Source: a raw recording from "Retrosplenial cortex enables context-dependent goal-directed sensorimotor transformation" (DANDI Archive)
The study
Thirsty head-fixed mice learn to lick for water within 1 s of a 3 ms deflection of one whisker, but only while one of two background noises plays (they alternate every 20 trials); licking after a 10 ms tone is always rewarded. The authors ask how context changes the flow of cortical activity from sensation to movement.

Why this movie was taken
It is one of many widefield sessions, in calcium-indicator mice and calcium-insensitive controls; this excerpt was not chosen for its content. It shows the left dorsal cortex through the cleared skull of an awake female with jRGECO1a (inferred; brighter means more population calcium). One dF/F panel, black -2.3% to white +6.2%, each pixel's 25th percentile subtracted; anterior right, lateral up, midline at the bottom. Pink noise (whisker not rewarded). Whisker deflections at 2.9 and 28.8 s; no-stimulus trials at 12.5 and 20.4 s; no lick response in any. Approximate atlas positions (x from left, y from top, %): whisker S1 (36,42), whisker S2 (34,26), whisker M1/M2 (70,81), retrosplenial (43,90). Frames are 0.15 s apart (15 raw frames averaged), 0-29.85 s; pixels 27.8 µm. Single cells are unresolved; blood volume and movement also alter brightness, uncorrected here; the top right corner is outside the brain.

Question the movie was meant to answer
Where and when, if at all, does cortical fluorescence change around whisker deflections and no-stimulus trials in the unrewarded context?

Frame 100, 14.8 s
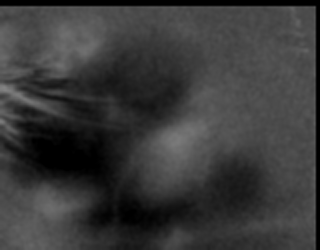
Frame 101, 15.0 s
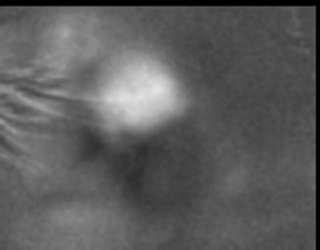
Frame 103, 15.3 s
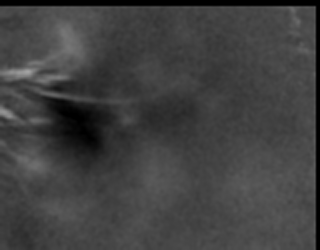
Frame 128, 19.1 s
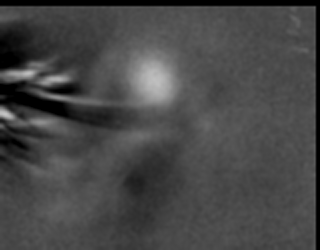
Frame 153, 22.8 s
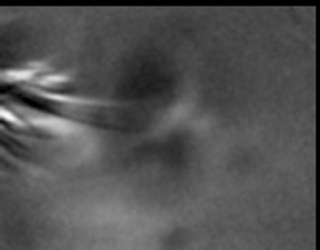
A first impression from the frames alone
Single-frame reversals may be an undersampled fast rhythm. Whole territories reverse in one 0.15 s step and reverse again soon after. S1 is in a trough at 14.8 s, near the top of the scale at 15.0 s and low by 15.2 s. Visual cortex drops below the scale at 25.8 s and rebounds by 25.9 s, then drops again at 27.6 s and is above reference by 27.8 s. Frames 0.15 s apart cannot resolve rhythms above about 3.3 Hz. From other work, awake mouse sensory cortex, including visual cortex, can show brief membrane-potential oscillations of a few hertz. I infer that some isolated 'flips', and the apparent switches between body maps, could be aliased or blurred samples of short 3-6 Hz bouts. That would change how the notes read their order and cause.

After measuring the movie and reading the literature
Fast cortical reversals: real, but rhythm unproven
Large patches of this awake mouse's cortex really do brighten and darken between frames 0.15 s apart, but only two episodes alternate for three or more steps, and these averaged frames cannot show whether they belong to a 3-6 per second rhythm.

The test that would decide this, counting cycles in the 100 Hz raw frames against face video and heartbeat, could not be run here.

The reversals themselves are there, 3 of 3. Whisker cortex goes 3.1, -0.8, 4.1, -0.2% in consecutive frames around 15 s; posterior, probably visual, cortex reaches the display floor at 25.8 and 27.6 s and is back above 1.5% one frame later. One correction: the 25.8 s fall began one or two frames earlier. The changes are organised: at 15 s the territory that falls is largely the one that rises, and the two posterior dips share a map (0.83) of about 10 mm2. Neighbours can move oppositely and the vessel-displacement proxy does not jump at 15 s, though it is less quiet at 25.8 s.

Do they alternate? Only 2 episodes in this clip last three or more steps. That is no more than phase-randomised data give at two of three thresholds, and more at the third. My earlier tile counts overstated this. PB175 has 7 such episodes against 1.8 by chance; PB176, PB174 and the second PB177 session have none. The one tdTomato control has none at a fixed threshold but one small one when scaled to its own variance. So repeated alternation appears in 2 of 5 calcium clips, two mice, and a calcium origin is likely but rests on one imperfect control.

Could the processing have made it? It cannot invent the up-and-down changes, but it can disguise their speed. Averaging 15 frames halves a 4 Hz signal, nearly erases 6 Hz, and folds anything above 3.3 Hz to lower frequencies. Subtracting the 25th percentile and clipping do not create reversals, though clipping hides the depth of the dips.

Rhythm or single events? I favour irregular fast transients at about 55% and true 3-4 Hz bouts at about 30%. Against my reading: a trailing undershoot two frames after events (-0.40), higher 2.7-3.3 Hz power than the same mouse's other session, a V1 bump near 2.9 Hz, and no working test that separates short bouts from transients. For it: few alternating episodes, and too little of a 5-6 Hz signal would survive averaging and indicator decay. The indicator's 150 ms half-decay in the line used allows such speed.

The caution about reading order between adjacent frames stands. Extending it to all map switches does not, since some states last many frames, such as the dark patch from 26.85 to 27.75 s.

The source paper, as searched, does not mention this. Three-to-six hertz widefield calcium fluctuations and 5-Hz visual-retrosplenial bouts are already published.

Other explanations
1. Short aliased or blurred 3-6 Hz bouts: about 30%. For: S1 peak-trough-peak-trough over frames 99-102, about 3.3 Hz; V1 spectral bump near 2.9 Hz; 2.7-3.3 Hz power 0.065 against 0.012 in this mouse's other session and 0.006 in tdTomato; trailing undershoot; such rhythms are known. Phase-randomised controls keep the spectrum, so failing to beat them does not exclude a rhythm. Against: only 2 alternating events, none beyond four steps; 15-frame averaging passes 0.70 at 3 Hz, 0.50 at 4, 0.30 at 5, 0.11 at 6, and with an assumed 150 ms half-decay 0.17, 0.09, 0.04, 0.01, so 5-6 Hz would need very large modulation.
2. Movement, blood, illumination or aliased heartbeat: about 12%. Against: opposite-signed neighbours, no displacement step. For: no haemodynamic correction; one small alternating event in the only control; the control also has large slower changes; raised displacement proxy at 173.
3. Epileptiform events: about 3%. Against: many are dips, 3-6%, shifting territory; published events are large stereotyped flashes.
The wider claim that map switches are aliased is only partly tenable: the dark S1-anterior patch lasts from 26.85 to 27.75 s.

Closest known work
Nearest: PMC7758730 (passages opened): widefield calcium in awake task mice; 3-6 Hz power is global, higher before misses, largest difference in somatomotor cortex. Same: signal type, awake task, band. Differs: power averages, not area-by-area reversals. Left as new: only the description of single-area reversals and two matching posterior dips in one clip.
PMC12894671 (passages opened): voltage imaging, spontaneous 5-Hz bouts in V1 with retrosplenial co-oscillation; cycles resolved there.
PMC8018737 (abstract only): familiarity-induced 5-Hz V1 oscillations.
PMC6181368 (passages opened): indicator kinetics.
PMC5604087 (passages opened): epileptiform flashes in GCaMP6 lines; differs in sign, size and stereotypy.

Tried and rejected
Duplicate frames: none. Displacement: no step at 100, 101, 176; less clean at 173 and 185. V1 bump near 2.9 Hz: few segments, and frequencies above 3.3 Hz fold in. Per-tile alternation count: tiles are not independent; replaced by event counts, which do not beat chance at two of three thresholds. 'No side lobes': withdrawn, see the -0.40 undershoot. Neighbour-step enrichment: uninformative. The tdTomato mask was cut back from its bright frontal artefact.

